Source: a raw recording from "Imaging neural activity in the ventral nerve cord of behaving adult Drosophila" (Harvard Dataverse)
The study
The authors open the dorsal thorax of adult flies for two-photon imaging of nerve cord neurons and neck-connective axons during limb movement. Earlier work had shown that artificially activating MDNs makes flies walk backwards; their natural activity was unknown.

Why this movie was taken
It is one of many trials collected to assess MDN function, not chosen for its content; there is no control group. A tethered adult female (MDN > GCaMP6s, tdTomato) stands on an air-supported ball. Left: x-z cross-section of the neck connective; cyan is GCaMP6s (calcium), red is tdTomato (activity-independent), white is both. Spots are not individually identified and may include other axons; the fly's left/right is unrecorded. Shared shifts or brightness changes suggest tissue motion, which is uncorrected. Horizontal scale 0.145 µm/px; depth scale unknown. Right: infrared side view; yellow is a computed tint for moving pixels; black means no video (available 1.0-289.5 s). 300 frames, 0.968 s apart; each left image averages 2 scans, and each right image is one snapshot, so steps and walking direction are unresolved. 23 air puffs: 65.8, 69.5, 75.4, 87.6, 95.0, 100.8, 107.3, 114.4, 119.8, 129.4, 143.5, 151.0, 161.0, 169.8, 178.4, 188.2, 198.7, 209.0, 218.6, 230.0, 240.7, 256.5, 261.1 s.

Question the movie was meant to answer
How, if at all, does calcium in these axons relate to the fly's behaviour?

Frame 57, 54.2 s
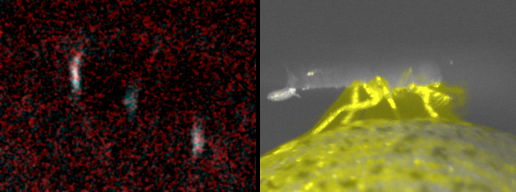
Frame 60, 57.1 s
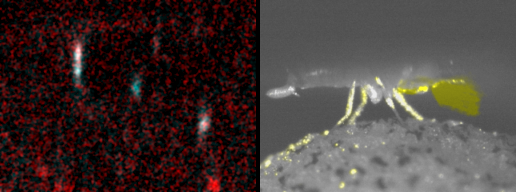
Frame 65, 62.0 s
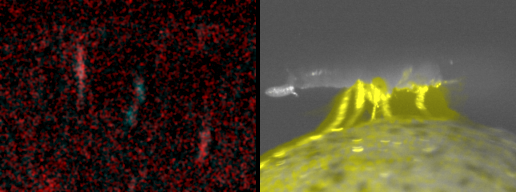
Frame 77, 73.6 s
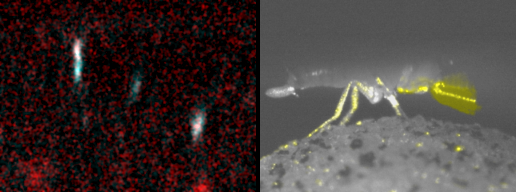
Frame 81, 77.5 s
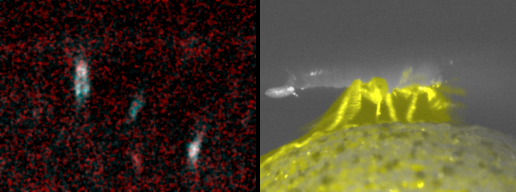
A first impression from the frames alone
Two kinds of standing: MDN axons active in full pauses, quiet when the fly stands with a limb sweeping. Seen: at 49.4 s the ball is nearly still, the visible legs (including the one at the front-leg end) look planted, and both outer axons are strongly GCaMP6s-dominated. At 130.7 s the ball has slowed, several legs look planted and both axons are bright. At 57.1, 253.7 and 255.6 s the ball is also still, but a limb at one end sweeps free of the ball, and the axons are mixed or tdTomato-weighted. The notes found the link with stopping inconsistent; splitting pauses by whether a limb sweeps may resolve this. Inference: a halt command may recruit MDNs, while grooming-like standing does not and may even exclude it. Against this, at 73.6 s a limb sweeps while calcium is raised (possibly decay from the 69.5 s puff), and at 112.3 s the fly pauses with quiet axons. There are few pauses, and 130.7 s follows a puff.

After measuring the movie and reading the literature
Planted legs alone do not predict nerve calcium
In one fly, a single still moment with all visible legs down had high calcium in presumed backward-walking nerve fibres while two of three pauses with a sweeping front leg had low calcium by their end, but in a second fly 8 of 18 motionless, legs-down pauses were below the trial's median calcium, so keeping the legs down does not by itself mean these fibres are active.

The decisive comparison cannot be made in this movie: it holds one motionless, legs-planted frame and three pauses with a sweeping limb.

Moonwalker descending neurons make flies walk backwards when activated. The first reader proposed that they are active in full halts and quiet when the fly stands with a limb sweeping. Most of the named frames are described correctly. At 49.4 s the ball is still, visible legs are planted, and both outer profiles have a high GCaMP/tdTomato ratio; at 59-60 s and 253.7-255.6 s the ball is still, a limb sweeps and the ratio is low. The second supporting example, 130.7 s, is not a standstill and follows a puff by 1.3 s.

Timing accounts for much of the contrast. Calcium rises within a frame or two and falls over several seconds. The 49.4 s frame is on a rise that began while the fly moved; the 57-60 s pause is on a fall; the 73.6 s sweep, soon after a puff, has raised calcium. Against moving frames at the same time since the last peak, 0 of 9 sweep frames are unusually low, though reference sets are small. On the other side, the planted frame exceeds all its matched frames, and front-leg motion correlates weakly with lower calcium in slow frames (r=-0.33, n=19).

Three movies of another fly test the planted half. Eighteen strictly still bouts range from the 9th to the 97th percentile of their trials, and 8 of 18 are below the median; the clearly quiet ones come from two of the three movies. Planting the legs therefore does not imply activity in that fly. The sweeping half is barely tested: this fly shows no sustained sweep, only three frames of strong front-leg motion as it stops (percentiles 0.95, 0.61, 0.95), and one movie has a weak correlation in the first reader's favour (rho=-0.21, p=0.03).

One side result may merit follow-up. In that fly, still frames have higher ratios than moving ones in 3 of 3 movies, and one standstill holds a flat plateau for about 25 s. Clipping alone does not produce the 1320 effect, since unclipped pixels show it, but tdTomato and some neighbouring spots change too, so part may be optical. The cause is untested: suppression of forward walking, pushing on the ball and other states are all open, and axon identity is unconfirmed.

The nearest paper, the source itself, ties MDN activity to brief backward walking and does not split standing in the passages read. Another opened study finds halts with grooming or ball pushing recruiting different neurons. The proposed split is not supported here.

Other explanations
1) The first reader's hypothesis (halt command recruits MDNs; grooming-like standing excludes them), about 0.08. For: f52 against the ends of the f60-63 and f263-265 bouts, and the weak correlations above. Against: 8 of 18 planted bouts below median in fly1; f77 is high while sweeping. The weaker form, 'sweeping standing tends to be quiet', is not excluded because fly1 has no sustained sweep.
2) The rise at f52 accompanies brief backward steps or attempts, the source paper's result; about 0.4 as cause of that rise (can coexist with the best explanation). Untestable: direction is not resolved.
3) Effort against the ball separates active from quiet standing, about 0.2. Ball-edge height showed no consistent relation (rho -0.40 to +0.32), but the measure is coarse.
4) Artefact. Tissue motion or focus, averaging of 2 scans, clipping or gamma: about 0.05 for the contrast within this movie, about 0.1 for the fly1 standing result. Against: quiet standing images are sharp and red; in 1320 the unclipped flank of the left axon has GCaMP 0.31 still against 0.09 moving with tdTomato 0.17 against 0.15. For: outer tdTomato is itself higher in active standing, and control spots are not perfectly steady.
5) The split holds only in fly3: untestable, about 0.05.

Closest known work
Nearest: PMC6197219 (opened), same archive. Same: putative MDN axons imaged in tethered flies, activity tied to brief backward walking. Different: no comparison of kinds of standing. What is left as new is only the side finding on sustained calcium in motionless standing (novel_case).
PMC11446846 (opened in passages): BRK neurons are recruited in only some halts, those with grooming or ball pushing; same idea of two kinds of halt, other neurons, opposite sign for grooming.
PMC8298091 (opened): adult Pair1, an MDN target, arrests forward walking but spares grooming-like small movements; activation, no MDN recording in the passages read.
PMC6097840 (opened): larval MDN promotes backward and stops forward crawling via Pair1.
PMC9605690 (opened): few descending neurons encode resting; MDN not separately reported in passages read.
PMC13001486 (opened): with Inx8 knocked down, MDN activation makes flies pause; artificial activation.
PMC7710706 (opened): MDN targets for backward stepping.

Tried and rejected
- Left-axon ratio in 1305: red too dim and noisy. My first bout table included it and gave extremes of +1.41 and -2.68; with the right pair alone the same bouts are 1.02 and -1.07, and 1305 has no clearly quiet planted bout. The a check values are withdrawn.
- First draft counted 1320 f206-208 as planted; a foreleg moves in it, so it is dropped. f247-251 and 1330 f50-56 are kept only for their strictly still frames.
- First draft said neighbouring spots do not change; a check shows some do, and this is corrected.
- Ball-edge height as a sign of pushing: inconsistent.
- Middle profile ratio in the main movie: red too dim.
- Walking direction: one snapshot per 0.97 s.

